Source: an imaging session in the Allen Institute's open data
# In mouse visual cortex, most interneurons fall during large gratings and some in layer 1 look elsewhere

A large, high-contrast drifting grating is a classic way to drive visual cortex, and inhibition might be expected to rise with it. In this mouse most inhibitory neurons did the opposite. Seven in ten were less active during a single two-minute block of gratings than in front of a blank grey screen, even while the animal ran.

The same cells also differed with depth. The deepest responded to the part of the visual field that their column represents and followed each short run within a fraction of a second. In layer 1, just under the brain surface, about a quarter of cells were suppressed by that part of the visual field, and some were best excited by places 20 to 40 degrees away. Layer 1 cells were also active in large bursts, sometimes together.

## The circuit and the experiment

Cortical inhibition comes from several families of GABA-releasing interneurons. As known from other work, parvalbumin cells inhibit the cell bodies of excitatory neurons. Somatostatin cells inhibit dendrites and other interneurons, and VIP cells mainly inhibit somatostatin cells. Layer 1 has its own interneurons, including neurogliaform cells, which lie among axons arriving from distant parts of the brain.

Here all families were targeted together with the calcium indicator jGCaMP8s, in a five-month-old female mouse. Two-photon imaging followed 489 cell bodies for 69 minutes in a column of primary visual cortex 400 µm wide. Eight planes, from 40 to 320 µm deep, were each sampled about 9.5 times a second. The 40 µm plane is taken as layer 1, although that layer may also include the 80 µm plane. The families cannot be told apart, so any family name given to these cells is a guess. Response sizes are changes in fluorescence, an indirect measure of firing.

The mouse had no task and was free to run on a disc. It ran 54% of the time, in bouts with a median length of 2.3 s. It first saw 12 minutes of small grating patches, each shown for a quarter of a second at one of 81 positions. Then came 80 large gratings, presumably filling the screen, each lasting 1 s with half-second gaps. Two minutes of grey and two of black followed. The last 51 minutes showed moving dots, designed to compare motion in a central disc with motion around it. The order of those dot conditions is missing, so only their average effect can be described. The pupil was not available as a measure of arousal.

## 1. Most of the inhibitory population falls during large gratings

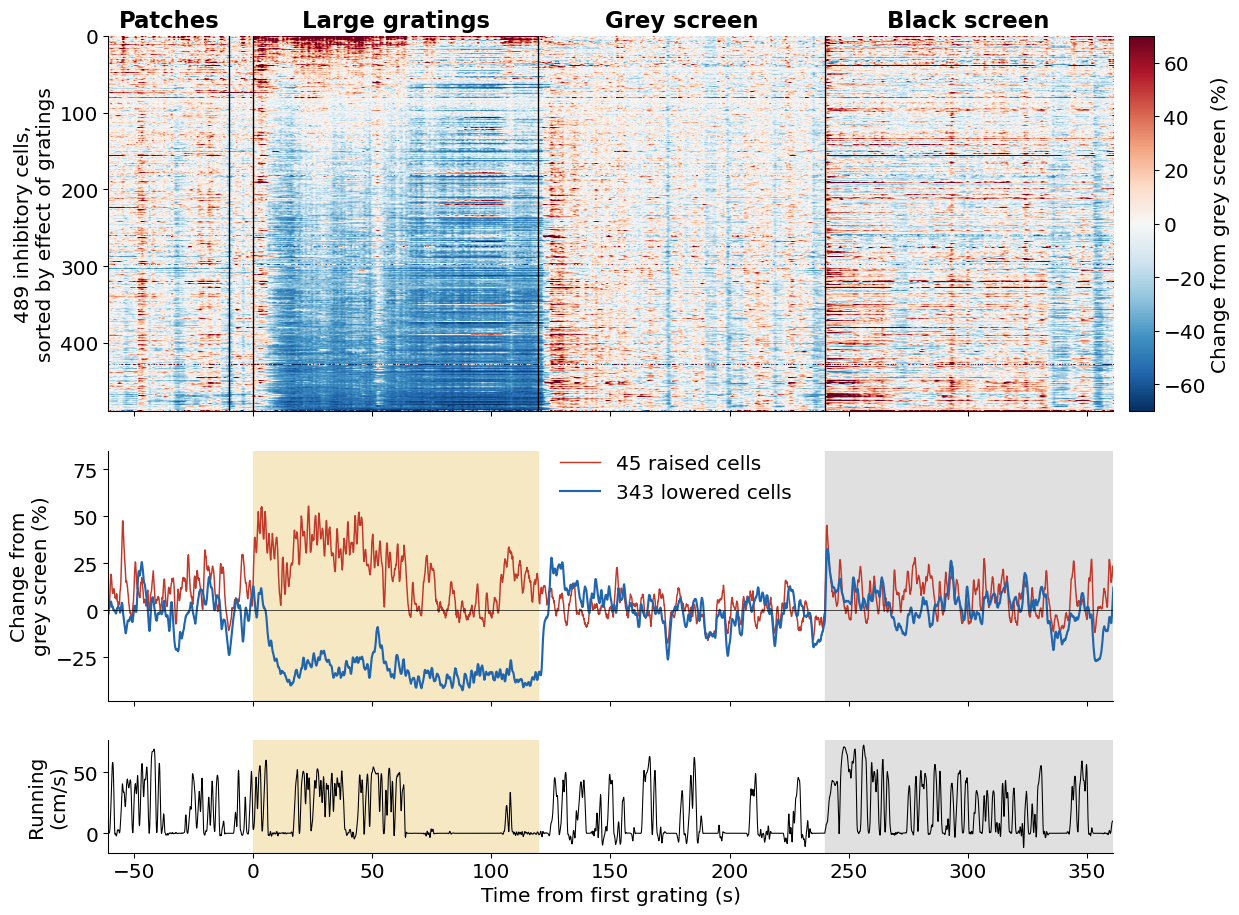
Each row in the top panel is one cell, and blue means less active than on grey. During the gratings, 343 of the 489 cells (70%) fell by more than 10%, and the median change across all cells was −23%. These figures compare running with running, at similar speeds of 36 and 34 cm/s. The lowered share reached 83% at 115 and 155 µm and dropped to 49% at 320 µm.

Slow fading of the signal does not explain this, because 326 of the 343 were also more than 10% below their level in the preceding patch period. Nor does the correction for neuropil, the glow of surrounding axons and dendrites: without it, 78% of cells were lowered. In similar comparisons elsewhere in the session, typically 4% of cells fell as far, and never more than half.

The suppression behaved like a state that took time to enter and leave. The first four gratings left the lowered cells near their grey level. The fall began after about 6 s, as the mouse paused, and persisted when it ran again. Only 48 cells dipped reliably with each individual grating. After the last grating the cells stayed down for about 1.5 s, then recovered from −34% to −9% in under a second, following a small twitch of the disc.

Other work shows that strong gratings can suppress VIP cells (Millman and colleagues, 2020). Large ones also suppress another family, the Sncg cells, although in that study brief gratings mainly excited all other families (Bugeon and colleagues, 2022). A share of 70% seems too large for VIP and Sncg cells alone. A plausible mechanism is that the prolonged large pattern suppresses the local excitatory network and so withdraws the drive that keeps interneurons active. However, the gratings came in a single block, and the delayed entry and abrupt exit suggest that a change in arousal contributed.

## 2. A small, deeper group goes the other way

Forty-five cells (9%) rose by more than 10% during the gratings. Similar numbers rose that far between other stretches of the session, and only 15 of the 45 responded reliably to single gratings. The ten strongest did stand out, rising by 50 to 113%, and all lay at 195 µm or deeper. The group was 38% above its grey level while the mouse ran, but only 4% above during a long rest. Forty of the 45 were also excited by a small patch at the column's own position. Their receptive fields, the regions of the screen that drove them, were compact: 26° across at half height, against 34° in lowered cells with a well-defined field.

This profile resembles that of somatostatin cells, whose responses to large stimuli are known to grow with running (Dipoppa and colleagues, 2018). Since somatostatin cells inhibit other interneurons, this minority might hold down the majority.

It did move against the patch-suppressed cells described next. Across some 1,900 dot presentations, the two groups' responses correlated at only 0.15 after allowing for running, whereas random groups from the same depths correlated at 0.8. Once the fluctuation shared by the whole population was set aside, the correlation was −0.43, against about zero for random groups. On the blank grey screen it was −0.66. This fits inhibition between the groups, though opposite inputs would do the same. Such inhibition is unlikely to explain the whole grating effect: when the mouse rested and the minority fell back, the majority stayed at least as deeply suppressed.

## 3. One small patch excites half the cells and suppresses one in seven

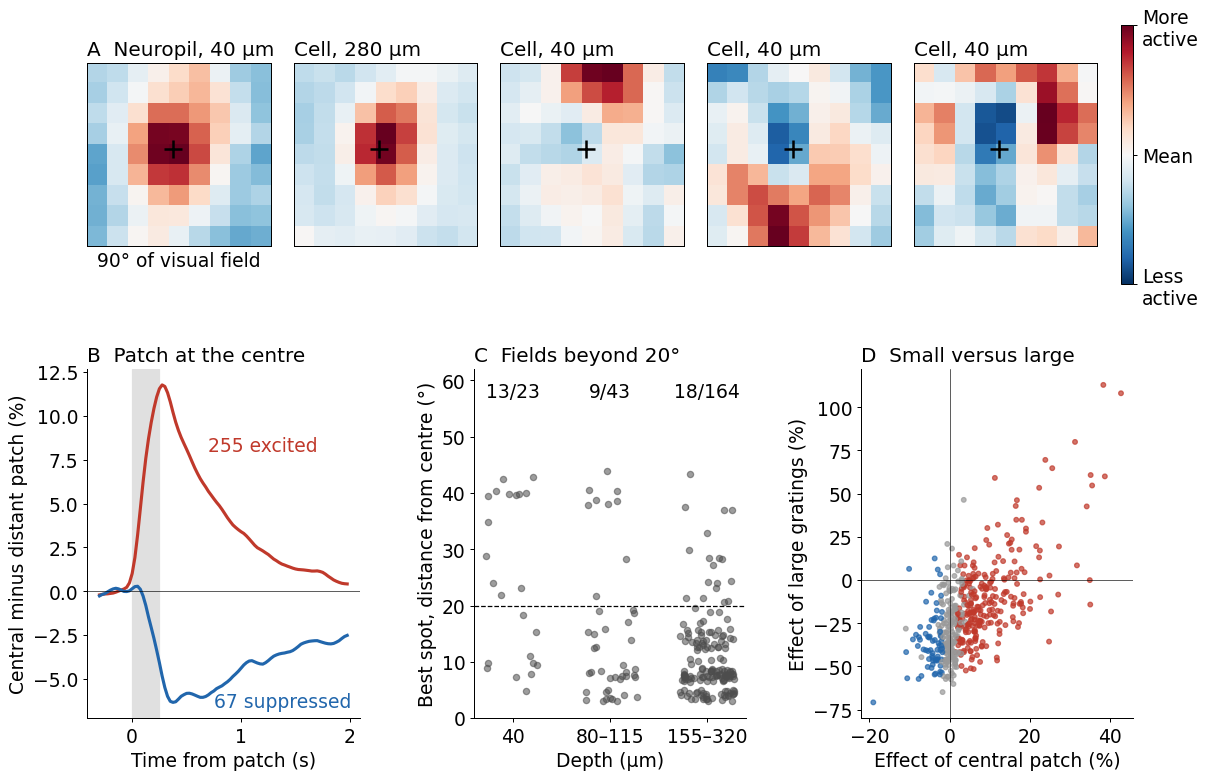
Patch position mattered to 397 cells (81%). The neuropil at every depth responded best to nearly the same place on the screen, called the centre here and marked by the cross in panel A. Compared with distant patches, a central patch excited 255 cells (52%) and suppressed 67 (14%). Every cell suppressed in the first half of the mapping had the same sign in the second.

The suppressed cells lay mostly near the surface, making up 24% of cells at 40 to 115 µm and 7% of those below. Their exact number depends on the neuropil correction, because the neuropil itself brightens at the centre. Even with no correction, at least 20 cells were suppressed, nearly all in the top three planes.

Excitation reached half its size about 0.1 s after the patch appeared. Suppression took about 0.2 s and was still present 2 s later (panel B). That order fits inhibition relayed through local cells, although calcium signals also fall more slowly than they rise. In auditory cortex, somatostatin cells are known to control the sensory responses of layer 1 interneurons (Abs and colleagues, 2018), and the same connection could be at work here.

A cell's response to the small patch predicted its response to the large gratings (rank correlation 0.55, panel D). The relation held after allowing for depth and for how closely each cell followed the animal's state, which argues that the grating effect is at least partly visual. Of the 67 patch-suppressed cells, 61 were lowered during gratings. So were 145 of the 255 patch-excited cells.

## 4. Some layer 1 cells respond to places their column does not represent

Cells in a column of visual cortex normally share one small part of the visual field, and the deeper interneurons obeyed this rule. Among cells whose best position repeated between the two halves of the mapping, those at 155 to 320 µm peaked a median of 8° from the centre. Only 18 of 164 (11%) peaked more than 20° away. In layer 1, 13 of 23 (57%) did so, several at the edge of the mapped area about 40° out (panel C). These 13 were about a fifth of all layer 1 cells. Most of the layer had no repeatable best position, and three cells in ten were excited at the centre.

Some layer 1 fields were simply displaced. Others had a suppressed centre with excitation off to one side (panel A). Six cells, scattered across nearly 300 µm of cortex, shared the same best spot at the edge of the map, which hints at a common input.

The neuropil around these cells peaked at the centre, so the distant fields were not borrowed from it. Without neuropil correction the contrast was smaller but still clear, at 26% in layer 1 against 4% in the deeper planes.

Layer 1 is known to receive long-range axons, including feedback from higher visual areas. These axons may excite some layer 1 cells from distant positions while the column beneath inhibits them. Such cells would inhibit the dendrites of local excitatory neurons most when something appears elsewhere, and release them when it appears in their own part of the scene. This is a hypothesis, as neither the axons nor the excitatory cells were recorded.

## 5. Deep cells follow each run closely, and upper cells lag behind

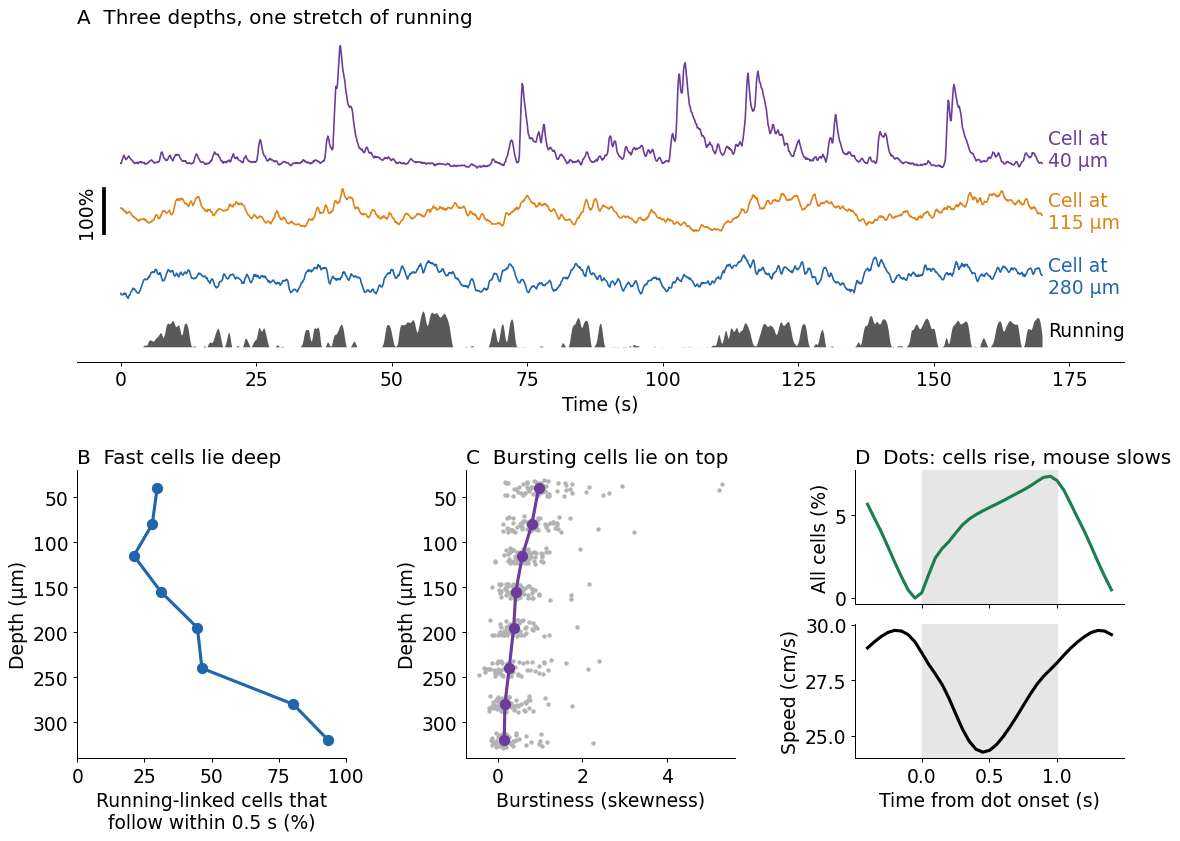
As expected, running raised most interneurons. During the dots, 425 cells (87%) were positively correlated with speed and about 5% negatively. Running predicted 55% of the variance in the population's mean activity in held-out stretches of time. The average response to the dots predicted only 3%.

The timing changed with depth. At 280 to 320 µm, 62 of 72 clearly running-linked cells (86%) best matched speed averaged over the preceding half second or less. At 40 to 155 µm only 49 of 182 (27%) did, and the typical cell reflected the preceding 2 s (panel B). Upper cells still followed single runs, falling halfway about 0.7 s after a stop, against 0.4 s for deep cells. A similar gradient appeared during patch mapping, and with no neuropil correction or a stronger one.

Patch responses fell by half in about 0.4 s in upper and deep cells alike, which suggests a difference in inputs. Slower calcium clearance remains possible, because most slow cells had no central patch excitation to compare. One guess is that deep cells, perhaps parvalbumin cells, receive fast excitation tied to movement, while upper cells follow slower neuromodulators such as acetylcholine. Interneuron subtypes are known to differ in their acetylcholine receptors (Bugeon and colleagues, 2022).

The shape of activity changed too (panels A and C). During the dots, deep cells varied almost symmetrically around a sustained level, whereas layer 1 cells produced large events from a quiet baseline. Skewness, which measures this lopsidedness, fell at every step down, from a median of 0.97 at 40 µm to 0.16 at 320 µm. In 48 minutes the median layer 1 cell had 29 events that at least doubled its baseline fluorescence. The median cell at 195 µm and below had none.

## 6. Dot onsets excite the cells and make the mouse brake

Dots appeared every 1.5 s. Compared with the half-second gaps between them, they raised 407 cells (83%) and lowered 47, with a median response of 4.5%. Activity built up throughout each one-second presentation (panel D). The response hardly wore off, and was 5.3% during steady running against 1.5% during stillness. Stray screen light indicates that the dots were bright on a dark background, so the cells may have responded to brightness as well as motion. Under a harsher correction that should cancel this stray light, 64% of cells were still excited.

The dots did not lift the population above its grey level. Over five minutes early in the period, comparing running with running, the median cell was about 1% below that level, while the small group raised by gratings was 32% above it. Dots may spare the majority because they recruit less suppression from the surroundings than gratings do.

The dots also changed behaviour. Mean speed fell from 30 to 24 cm/s, with its minimum about half a second after onset. Of 500 stops, 58% fell in the surrounding third of the cycle. Because the cells rose while the mouse slowed, running cannot account for their response.

The braking weakened from 24% in the first quarter to 13% in the last, but at matched starting speeds only from 32% to 24%. Large gratings slowed the mouse too, from 17 to 11 cm/s on average. The braking is probably a brief orienting pause to any large change on the screen.

## 7. A superficial group climbs during long rests

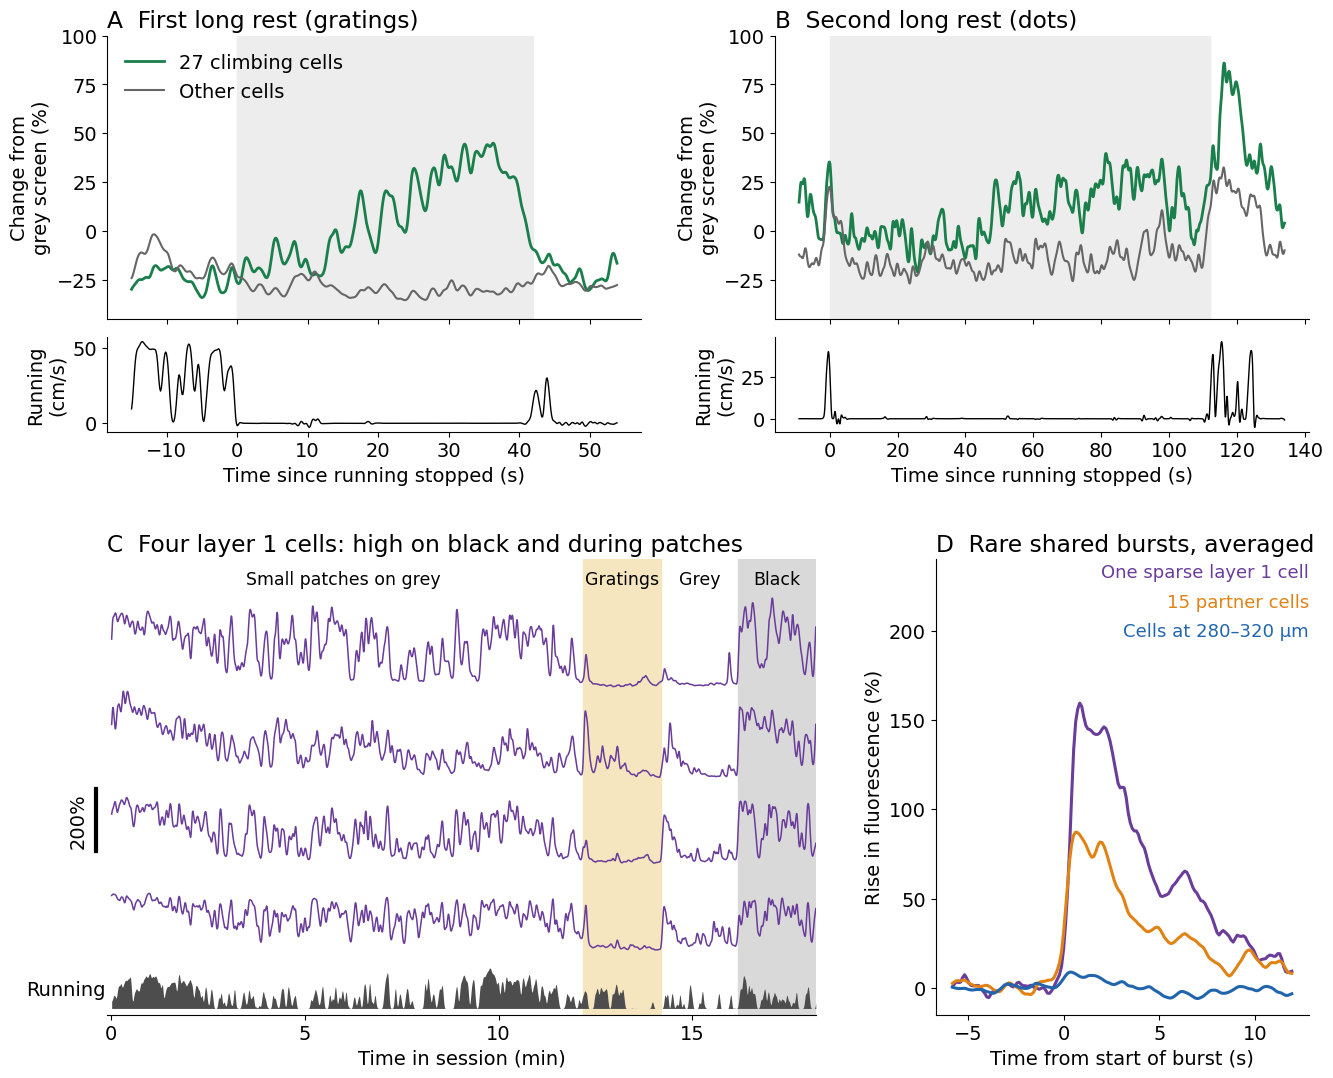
The mouse stopped for more than half a minute only twice, for 42 s during the gratings and for 112 s early in the dots. Most interneurons were low in both rests, about half as far below grey in the second. In the first, 27 cells climbed over about 30 s, by a median of 50% of their grey level (panel A). Twenty-two of them lay in the top three planes. Their surrounding neuropil stayed nearly flat.

In the second rest all 27 rose again, by a median of 28% against 6% for other cells, this time in a step after about 45 s (panel B). At other times they also fluctuated together beyond what the whole population shared, with a mean correlation of 0.16 against 0.02 for random groups from the same depths.

These cells do not simply signal stillness. They fell as the first rest ended but surged when the second ended, and most were weakly positively correlated with running overall. One neurogliaform-type subtype is known to be most active in the synchronized cortical state of low arousal (Bugeon and colleagues, 2022). The climb may mark a slide into that state, but two rests are too few to establish it.

## 8. A few layer 1 cells stay high for minutes, and many burst together

When the grey screen turned black, the mouse began to run and 82% of cells jumped within a second. Afterwards the population returned to its earlier level, with a median change of −2%. Four layer 1 cells stayed high, at 91 to 162% above grey when running is compared with running. They did not need darkness for this. During patch mapping on a lit screen they averaged 70 to 133% above grey, and in the session's first two minutes they were at least as active as on black (panel C). All four were suppressed by a central patch. They may follow arousal, rising when the situation is new and being held down by visual drive to their column.

Another layer 1 cell had no detectable receptive field and was almost silent through the 12 minutes of patches. In the last 48 minutes it produced 19 separate bursts, a median of 161 s apart. A typical burst lasted about 5 s and raised its fluorescence by 240%. Fifteen other cells, up to 300 µm away, rose by more than 50% on average at these moments, while the deepest cells changed little (panel D). Twelve of these partners lay in layer 1, including three of the four cells above. At other moments matched for running speed and dot timing, no more than five cells rose as much.

Most bursts began while dots were on and the mouse was running. A particular dot pattern meeting a peak of arousal could trigger them, through long-range axons that contact many layer 1 cells at once. Layer 1 neurogliaform-type cells are known to inhibit dendrites for a prolonged time (Abs and colleagues, 2018), so each burst might damp top-down input across the column for several seconds.

## What this column suggests

In this one mouse, most interneurons were substantially active in front of a blank screen and fell during a strong visual pattern, while a small, deeper group rose. Deep cells reported what was happening at the column's own place in the scene and what the animal was doing at that moment. Cells near the surface more often reported other places and slower changes of state. The receptive fields and running timescales rest on thousands of patches and hundreds of runs. The effects of gratings, the black screen and long rest each rest on one or two episodes and most need repeating in other animals.

